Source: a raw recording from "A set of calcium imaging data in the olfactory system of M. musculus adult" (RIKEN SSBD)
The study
The authors use in vivo two-photon GCaMP imaging at several levels of the adult mouse olfactory system, comparing activity during nasal airflow (natural breathing, artificial sniffing or continuous flow) and during odors at several dilutions.

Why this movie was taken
It is one trial of a series that includes odor trials and trials with increased nasal airflow. This one is labelled amyl acetate 1:2000 (odor and dilution inferred from the file label). The field is olfactory bulb glomeruli, with signal inferred to come from mitral/tufted cell dendrites; the GCaMP variant is not recorded. Artificial sniffing is inferred, one cycle per 0.6 s. Both panels show the same 402 x 24 µm strip (0.66 µm per pixel, enlarged 3x). Top: fluorescence in gray, lightly smoothed. Bottom: dF/F against the mean of 36-41 s, 4 µm blur: black no change, red +30%, yellow +80%, white +150% or more, blue -25%, cyan -50%. 270 frames, 0.104 s apart, each the mean of 3 scans, cover 36.0-63.9 s of a 70 s recording. Stimulus times are not recorded; onset near 43 s is inferred from other sampled trials, offset unknown. No motion or bleaching correction; the narrow strip shows only part of the field.

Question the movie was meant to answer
Does the calcium signal in these glomeruli change during the amyl acetate trial, and if so when, where and in which direction?

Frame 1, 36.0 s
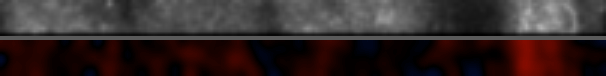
In the olfactory bulb, each glomerulus is a ball of neuropil where axons of sensory neurons sharing one odorant receptor release glutamate onto the apical tufts of mitral and tufted cells, under control of local inhibitory interneurons. This strip crosses several such territories, seen as patches of textured GCaMP fluorescence separated by dimmer gaps that are probably periglomerular cell bodies, neuropil or vessels. The signal, inferred to come from mitral/tufted dendrites, reports calcium entering as those tufts depolarize and fire. Other work shows that airflow alone can drive some glomeruli, to an extent that seems to depend on the receptor (PMC13116878), partly because olfactory sensory neurons are mechanosensitive, so inhalation sets a rhythm onto which odor input is added. The trial asks whether amyl acetate raises calcium here, lowers it through inhibition, or leaves it unchanged.

The odor is presumably still several seconds away, yet the tissue is not uniformly at rest. The brightest glomerulus, beyond the widest dim gap, stands about 12% above its own 36-41 s mean, while its neighbours sit within about 5% of theirs. Its tufts are therefore probably in a spontaneous or sniff-driven calcium peak. One frame cannot distinguish these, and brightness alone may reflect denser dendrites or stronger GCaMP expression.

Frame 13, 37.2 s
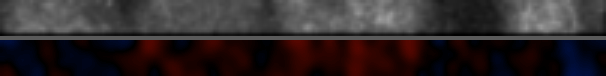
The tufts of the brightest glomerulus let their calcium fall from the earlier peak, then recover, all before the presumed odor. Their GCaMP signal drops quickly at first, reaches its 36-41 s mean by about 36.4 s, and sinks to roughly 9% below it by 37.0 s. By 37.2 s the glomerulus is back at its mean, with only its outer edge still low.

The fall lasts about 1 s, longer than one inferred 0.6 s sniff cycle, so a simple one-peak-per-sniff rhythm does not explain it. More likely a burst ended, and calcium extrusion plus slow GCaMP unbinding shaped the decline. The dip need not mean active inhibition, although periglomerular inhibition could contribute.

The other territories do carry a small rhythm. The far-end glomerulus swings by about 3-5%, peaking near 36.5 and 37.0 s, and the middle territory peaks near 36.1, 36.7 and 37.2 s. That spacing matches the inferred sniff, and the two peak at different moments, which suggests that each receives airflow-timed input at its own sniff phase.

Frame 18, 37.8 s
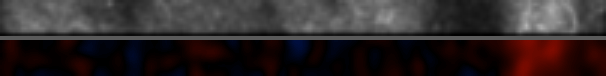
The brightest glomerulus starts a second calcium rise, still well before the presumed odor. Its tufts slip back slightly below their mean until about 37.5 s, then GCaMP climbs across most of the glomerulus within about 0.3 s, to roughly 12% above the mean. This rise is faster than the earlier decline, as expected when a burst of firing opens calcium channels quickly and clearance is slower.

The previous comparable high was at or before 36.0 s, about three inferred sniff cycles ago, with only a brief return to the mean at 37.2 s between them. Airflow may therefore time the peaks while something slower sets their size. In bulb slices, external tufted cells burst spontaneously, but at about 2-3 Hz (PMC5776129), faster than these highs, so a slow swing in network excitability or in sensory drive is probably added.

The far-end glomerulus rises by about 5% at nearly the same time and falls again by 37.9 s, when the middle territory is on its own small rise. These staggered swings fit sniff-timed input with glomerulus-specific phases better than a shared tissue movement.

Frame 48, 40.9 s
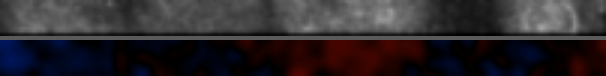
Before the presumed odor, every glomerulus ripples with the sniff, each at its own phase. The brightest one makes a second, smaller peak of about 8% at 38.4 s, 0.6 s after the one at 37.8 s, so one sniff apart. Its slower high then ends: the tufts drop below their mean by 38.7 s, reach about 6-7% below near 39.5-39.9 s, and return close to it by 40.4 s.

The far-end glomerulus is the most regular, rising and falling by about 3% every 0.6 s, with its slow level easing from about 1% above its mean to 2% below. The middle territory follows the same period about 0.3 s later. The glomerulus across the dim gap from the brightest one joins with weak pulses, the largest reaching only 6% at 40.9 s for about one frame.

Opposite changes in two glomeruli at one instant therefore reflect different sniff phases and need no inhibition between them. In other work, airflow without odor times activity at the input and output of the bulb (PMC7378796). Later odor changes must exceed both this ripple and the slow swings of the brightest glomerulus.

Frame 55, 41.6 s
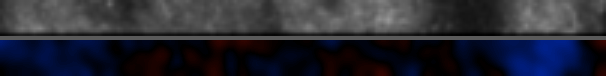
The tufts of the brightest glomerulus lose calcium again, reaching the trough of one sniff cycle on a slowly falling level. Their GCaMP signal lies at or slightly below its mean until 41.4 s, then falls within about 0.2 s to 11% below it across most of the territory, the deepest point so far. The timing fits the airflow rhythm, but the depth suggests that tonic drive is also declining, through weaker sensory input or periglomerular inhibition. The drop precedes the presumed odor, but onset is only inferred, so it cannot be firmly called spontaneous.

The small rise in the glomerulus across the dim gap is gone by 41.1 s and behaves like one pulse of sniff-timed input. The far-end glomerulus reaches its mean near 41.2 s and is about 5% below it by 41.5 s, again within its usual 0.6 s swing. No territory shows sustained activation yet.

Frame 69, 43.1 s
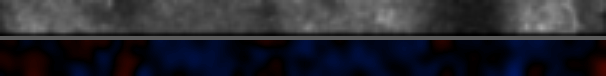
The tufts of the brightest glomerulus stay in a low-calcium state up to the inferred odor onset, still paced by the sniff, and no territory shows a clear odor response yet. Their GCaMP signal averages about 6% below its 36-41 s mean and swings between roughly 2% and 11% below it, with troughs near 41.6, 42.2 and 42.8 s, one inferred sniff apart. Because that mean includes the earlier high periods, the low level probably reflects weaker tonic drive and needs no added inhibition.

The far-end glomerulus dips at nearly the same times, near 41.5, 42.1 and 42.8 s, and recovers to its mean between them. The two are therefore driven at similar sniff phases, while the middle territory peaks when they are low. Such fixed offsets fit airflow acting on different receptor types better than a rigid movement, and the tissue shifts in plane by only about 0.1 µm with the rhythm. The glomerulus across the gap stays within 3% of its mean.

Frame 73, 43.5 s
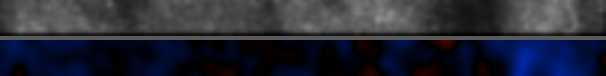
The tufts of the brightest glomerulus reach another sniff-timed trough just after the inferred odor onset, which is no evidence yet of odor-evoked suppression. Their GCaMP signal is close to its mean at 43.2 s, then sinks step by step over about 0.3 s to 11% below it, deepest on the side facing the dim gap. The previous troughs were at 41.6, 42.2 and 42.8 s, so this one arrives on schedule and is no deeper than the first.

The far-end glomerulus again dips in the same cycle, to about 6% below its mean at 43.4 s, and is recovering by 43.5 s. Four matching cycles make airflow timing the best explanation. Movement is a weaker one, because the middle territory follows the same period at nearly the opposite phase. The glomerulus across the dim gap stays within about 1% of its mean. No territory shows clear excitation.

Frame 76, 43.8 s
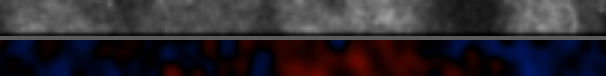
The glomerulus just across the dim gap from the brightest one takes up calcium, the first candidate for odor-evoked excitation in this strip. Its tufts sit within 1% of their mean until 43.7 s, and by 43.8 s GCaMP is up by about 6% on average and up to 13% in patches, sharply bounded on its far side. Such a quick rise that fills one territory fits synchronized glutamate input from sensory axons, spread through the tufts by external tufted cells and gap junctions. If onset was near 43 s, a delay of under 1 s is plausible for an odor waiting on the next inhalation. However, this glomerulus reached the same 6% near 40.9 s as part of its sniff rhythm, so persistence must decide.

The brightest glomerulus meanwhile climbs out of its sniff trough to about 5% below its mean. The far-end and middle territories stay within their usual ripple, so brightness is not changing uniformly.

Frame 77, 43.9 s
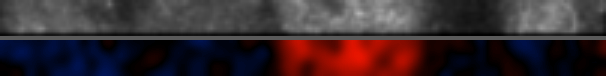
The glomerulus across the dim gap from the brightest one is now strongly excited, and this is the clearest odor-response candidate so far. Its tufts triple their calcium rise within one frame, with GCaMP going from about 6% to 19% above the mean, and to 30% in places, across nearly the whole territory. That is three times its largest earlier pulse. The steep, synchronous climb probably reflects a volley of glutamate from sensory axons, amplified by external tufted cells, with calcium entering faster than it can be cleared.

The rise stops sharply at both borders, as expected if its input comes from one receptor type. The brightest glomerulus is almost back to its mean, on the rising half of its sniff ripple, and the far-end glomerulus sits about 4% low, also within its ripple, so lateral inhibition is not established. A spontaneous burst is now less likely, because no glomerulus has been this high before, but an effect of nasal airflow cannot be told from odor in this trial alone.

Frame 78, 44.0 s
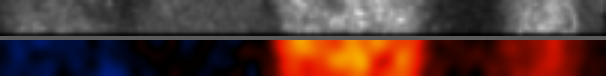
The excited glomerulus keeps accumulating calcium, and its brightest neighbour across the dim gap now joins it. In the first, GCaMP climbs from about 19% to 45% above the mean in one frame, so its tufts far exceed every earlier fluctuation in this movie. In the companion trial of the same field, raised airflow leaves this glomerulus at baseline, so amyl acetate is the best explanation here.

The brightest glomerulus goes from near its mean to about 20% above it, strongest toward its outer side, roughly 0.2 s after its neighbour began. That already passes its pre-odor highs of about 12%, so stimulus drive is likely. Its cause is less clear: in the airflow trial the same glomerulus rises by 22% at 43.9 s without added odor, so mechanosensory drive of its sensory axons could explain this onset, alone or together with odor.

The gap brightens by about 5%, perhaps from out-of-focus dendrites. The far-end glomerulus stays slightly low, arguing against a field-wide brightness change.

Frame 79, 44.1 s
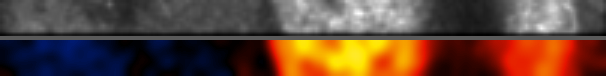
The tufts of the brightest glomerulus are now clearly excited too, but their drive cannot be assigned to amyl acetate alone. Their GCaMP signal climbs in one frame from about 20% to 40% above the mean across nearly the whole territory, three times the highest pre-odor peak. Its start, 0.2 s after its neighbour's, fits within one inferred sniff, so the same inhalation could drive both. In the companion airflow trial this glomerulus climbs just as abruptly and its neighbour does not, so here it may be responding to flow, to odor, or to both.

The first-excited glomerulus keeps loading calcium, from about 45% to 64%, unevenly, perhaps because sensory input or labelled dendrites differ between its subregions. The gap between the two rises by about 8%, far less than either glomerulus, so excitation remains largely confined. The far-end glomerulus sits about 6% low, no deeper than its usual sniff trough, and gives no sign of lateral inhibition.

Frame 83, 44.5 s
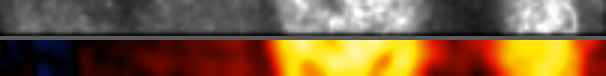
The tufts of both excited glomeruli keep loading calcium, now in steps rather than one smooth climb. GCaMP in the brightest glomerulus rises steeply to about 73% above its mean by 44.3 s, then slows to about 83%. In its first-excited neighbour the climb stalls at 71-77% from 44.2 to 44.4 s, then jumps to about 91% by 44.5 s. The second step comes roughly one inferred 0.6 s sniff after the first, so successive inhalations are probably summing within the slow GCaMP signal.

Two or three pockets in the first-excited glomerulus stay weaker in the same places, which suggests fixed anatomy, such as less responsive dendrites, rather than moving activity.

A third territory now responds. The middle glomerulus on the other side of the first-excited one stays near its mean until 44.3 s, then rises to 9-12%, well above its earlier ripple of about 2%. It was still at baseline while its neighbour passed 70%, so out-of-focus light from that neighbour explains it poorly; weak, later odor input fits better. The far-end glomerulus returns to its mean, which gives no support to early lateral inhibition.

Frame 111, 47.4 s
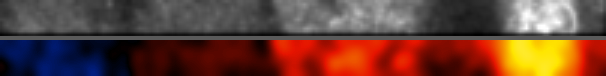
The two excited glomeruli part ways: one loses its calcium while the other holds it. The first-excited glomerulus peaks at about 95% above its mean at 44.6 s, sags to 69% by 46.0 s, then reaches 29% by 47.4 s, with rebounds at 45.2, 45.9, 46.5 and 47.1 s that match the sniff. Its brighter neighbour reaches 102% at 45.5 s and is still about 80% up. Receptor adaptation or feedback inhibition could explain the faster loss; in other work, fading glomerular responses mostly reflected the sensory neurons themselves (PMC4585128).

The middle territory answers each sniff. It reaches 19% at 45.1 s, then 16, 14 and 11% in later cycles, falling to 5-8% between them. The companion airflow trial shows no such rise, so amyl acetate probably drives this glomerulus weakly.

The gap rises with its neighbours to about 25% from 44.7 to 46.0 s, then falls, as out-of-focus dendrites would.

The far-end glomerulus rises to 7% at 45.0 s, then sinks to 7% below its mean. The airflow trial reproduces this rise and fall while the first-excited glomerulus is silent, so lateral inhibition from that glomerulus is not needed.

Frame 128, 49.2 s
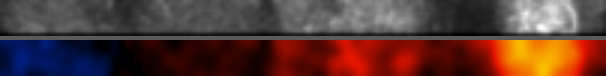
The two excited glomeruli keep losing calcium, and a sniff-timed ripple rides on the decline. In the first-excited glomerulus, GCaMP peaks at about 40% above the mean at 47.7 s, 35% at 48.2 s and 29% at 48.9 s, falling to about 19% by 49.2 s. Those peaks lie about 0.6 s apart, so each inhalation still delivers a pulse of input as adaptation, inhibition or odor clearance advances.

The brightest glomerulus falls from about 80% to 61%, and its ripple runs nearly opposite to its neighbour's, with crests near 47.4, 48.0 and 48.4 s. The middle territory keeps its own timing, peaking at about 9% near 48.0 s and 8% near 48.7 s. In other work, airflow and odor set glomerulus-specific sniff phases. Three different phases side by side fit that explanation, whereas a rigid movement would shift all of them together, and the tissue barely moves in plane.

The far-end glomerulus stays about 9% low without recovering. Bleaching alone fits poorly beside territories that remain raised, but reduced tonic drive and lasting inhibition cannot be separated here.

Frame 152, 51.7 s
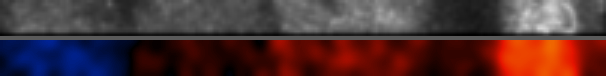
Each sniff keeps delivering input to the two excited glomeruli as their slow calcium level declines. GCaMP in the brightest glomerulus falls from about 61% above its mean to 46-57% between 49.6 and 51.0 s, then to about 38-44%. Its first-excited neighbour falls from about 19-26% to 13-19%, with crests at 49.5, 50.1, 50.7 and 51.3 s. This unbroken 0.6 s rhythm means the drive is renewed and not merely decaying; the simplest reading is that the stimulus is still on.

The first-excited glomerulus has also changed its sniff phase. Before the odor it peaked almost together with the middle territory; it now peaks about 0.2 s after it, while the brightest one keeps its earlier lead. The companion airflow trial shows no such shift, so amyl acetate probably retimes this glomerulus.

The far-end glomerulus stays about 10% low up to a sharp border, beyond which the next territory is slightly raised, so uniform bleaching fits poorly. Because the airflow trial produces the same decrease, reduced tonic drive or inhibition linked to airflow is likelier than an odor-specific effect.

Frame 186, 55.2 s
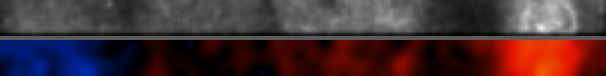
The two excited glomeruli settle into a slow tail that is still refreshed by every sniff. The brightest one loses little calcium over 3.5 s, with GCaMP staying at about 33-46% above the mean, too flat to be indicator decay. The first-excited glomerulus slips only from about 13-18% to 9-14%, with crests every 0.6 s, including 52.5, 53.1, 53.7, 54.3 and 54.9 s. The phase difference between them persists, the brightest peaking about 0.24 s after its neighbour. Adaptation has therefore reduced the response to each inhalation without ending it, and odor or flow is probably still present.

The far-end glomerulus stays about 11% low and shows no recovery, even though its excited neighbours have fallen well below their peaks. Inhibition that simply followed their activity should have eased. The airflow trial reaches the same level at this time with only the brightest glomerulus modestly active, so reduced tonic drive or lasting inhibition tied to airflow fits better; local focus drift remains possible.

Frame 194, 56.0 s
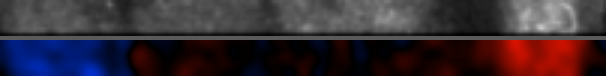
The drive to both excited glomeruli appears to stop. The first-excited glomerulus makes one more sniff-timed peak, about 14% at 55.5 s, the latest in its regular 0.6 s series. It then falls without a break, to 6% at 55.8 s and 1% at 56.0 s, well past the 9% floor of its recent troughs, at the time when the next rise was due.

The brightest glomerulus holds at 33-38% until 55.8 s, then drops to 29% and 21% by 56.0 s. Two glomeruli that had been rippling at nearly opposite phases now fall together, which points to a shared cause such as the end of the odor or of the airflow rather than a trough between sniffs. The dim gap declines only slightly, from about 6% to 4%, and the middle territory stays near 2%, so brightness is not falling everywhere.

The far-end glomerulus stays about 12% low, still without recovery.

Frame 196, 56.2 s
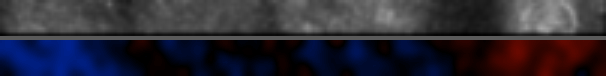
The tufts of the brightest glomerulus rapidly lose most of their remaining calcium signal: GCaMP falls from about 21% above the mean to 14%, then 8%, within 0.2 s. The first-excited glomerulus slips through its mean to about 3% below it, and the middle territory settles near 1% below. After seconds of sniff-by-sniff renewal, this parallel fall suggests that the lingering drive has stopped, as odor clears or airflow drops, and that calcium is now being cleared. Periglomerular inhibition possibly helps.

The drop is spread over several frames rather than one jump, and the texture of the glomerulus and its rim remain in place. A focus or tissue shift is therefore not required, although a small one cannot be excluded. The far-end glomerulus hardly changes, at about 11-12% low, which also argues against uniform dimming. Whether the brightest glomerulus rebounds will help separate a transient dip from the end of its response.

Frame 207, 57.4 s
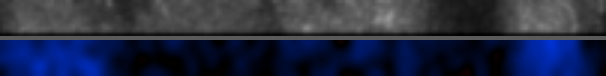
The brightest glomerulus ends its response and then goes quieter than before the odor. Its tufts show no rebound: GCaMP falls from about 8% above the mean to baseline by 56.4 s and 7% below by 56.7 s, lingers near 10% below, then reaches about 14% below at 57.4 s. The first part of this fall, with a time constant of about 0.6 s, is what is expected once drive stops and calcium is cleared.

The undershoot is deeper than any dip before the odor, so loss of earlier bursting alone is not sufficient. Adapted receptors, after-hyperpolarization or lingering periglomerular inhibition could silence the tufts; calcium imaging cannot separate these. The companion airflow trial ends with a similar, slightly weaker undershoot in this glomerulus, so amyl acetate is not needed for it.

The first-excited glomerulus sits about 5% low despite its strong response, and the gap is near baseline, which argues against uniform dimming. The far-end glomerulus remains about 14% low.

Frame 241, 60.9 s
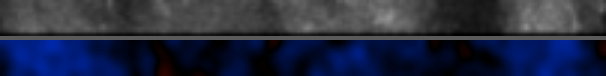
The brightest glomerulus stays in a low-calcium state for the whole 3.5 s after its response. Its GCaMP signal averages about 13% below the mean and moves between roughly 8% and 16% below, shallowest near 58.5 and 60.8 s, with no burst like those near 36 and 38 s. A faint sniff ripple of 1-2% survives here and in the far-end and middle glomeruli, so airflow still reaches the epithelium and the tufts are subdued rather than disconnected.

Before the odor these tufts averaged at most about 6% low even when not bursting, so tonic drive has probably dropped as well, through adapted receptors, after-hyperpolarization or lasting periglomerular inhibition. In other work, suppressed mitral/tufted calcium was nearly always accompanied by less glutamate input (PMC8059884), which makes reduced sensory drive a serious candidate.

The far-end glomerulus, never strongly excited here, also remains about 11-14% low, so a strong preceding response is not required for such a drop. The middle territory is about 3% and the first-excited glomerulus about 5% low. Uniform bleaching therefore fits poorly, though local focus drift remains possible.

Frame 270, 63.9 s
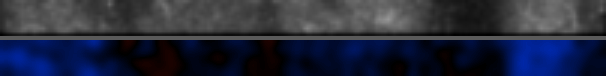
The brightest glomerulus stays subdued through the end of the movie, while the far-end glomerulus recovers a little. GCaMP in the brightest one remains roughly 9-15% below its mean, with no burst, so its tufts have now been in a low-calcium state for more than 6 s. Adapted receptors, after-hyperpolarization or lasting periglomerular inhibition could all sustain this.

The far-end tufts, averaged over whole sniffs, ease from about 11% low near 60 s to about 9% low at the end, with single frames between 7% and 11%. Bleaching would not reverse, so slowly fading inhibition or returning tonic drive fits better, with focus drift still possible. The middle territories stay a few percent below baseline.

Overall, two glomeruli are strongly excited from about 43.8-44.0 s and a third weakly from 44.4 s, until drive ends near 55.7 s. The companion airflow trial excites only the brightest of these three and repeats the far-end rise and fall. The first-excited and middle responses are therefore probably due to amyl acetate, while airflow could explain part of the brightest response and the decreases.

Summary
In each glomerulus, sensory axons sharing one receptor excite mitral and tufted cell tufts, which local interneurons restrain; GCaMP, inferred to be in these tufts, reports the calcium entering as they depolarize. Before the presumed odor, all glomeruli rippled by a few percent every 0.6 s, each at its own sniff phase, and the brightest also had slower highs of about 12% near 36.0 and 37.8 s. From 43.8 s its neighbour across the dim gap loaded calcium rapidly, the brightest followed at 44.0 s, and the middle territory rose weakly from 44.4 s.

The neighbour peaked at about 95% at 44.6 s and fell to 29% by 47.4 s. The brightest reached about 100% near 45 s and still held 35-38% at 55.2 s. The middle territory peaked at 19% at 45.1 s, pulsing with each sniff. Both strong responses collapsed together from about 55.7 s, probably when the stimulus ended; the brightest then stayed about 13% low. The far-end glomerulus rose to 7% at 45.0 s, sank to 14% low by 57 s and recovered slightly. These percentages are lower limits, because detector offset was not subtracted.

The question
Yes. Calcium rises strongly in two glomeruli and weakly in a third within about 1.5 s of the inferred onset, and falls in the far-end one from 46 s and in the brightest after 56.4 s. The evidence is 43.7 s, with none active; 43.8-44.1 s, with both strong rises inside sharp borders; 45.1 s, with the middle territory raised; and 57.4 s, with both decreases. The companion airflow trial of the same field helps assign causes. There, the first-excited and middle glomeruli stay near baseline during stimulation, so amyl acetate probably causes their responses. The brightest rises by about 50% and later undershoots, and the far-end one rises and then falls by up to 15%, all without added odor. Airflow could thus explain the far-end changes and part of the brightest response, which is about twice as large here. This rests on one trial each; stimulus times and the flow during the odor trial are not recorded.

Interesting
1. The first-excited glomerulus changes its sniff timing. Relative to the middle territory, it peaks 0.05 s earlier before the stimulus, 0.18 s later during it, and almost together afterward; the airflow trial shows no shift and the brightest glomerulus keeps its phase. Odor may be coded in timing as well as size. I am confident of the shift in this trial, less of its generality. Test with repeated trials, several dilutions, recorded sniff onset and imaging of sensory axons.

2. The brightest and far-end glomeruli both end low, and airflow alone reproduces this. Stronger flow may adapt mechanosensitive sensory neurons, lowering tonic drive, or recruit lasting inhibition. I am confident of the decreases, not of the mechanism; local focus drift also remains possible. Test with glutamate imaging on the tufts, a calcium-insensitive reference dye, and local GABA receptor block.

3. The response of the first-excited glomerulus shrinks about eightfold while each sniff still evokes a pulse until 55.5 s, whereas the brightest holds longer. Receptor adaptation, feedback inhibition or a mixture of odor and flow drive could differ between them. Test by separating odor from flow changes, and with continuous flow in place of sniffs.

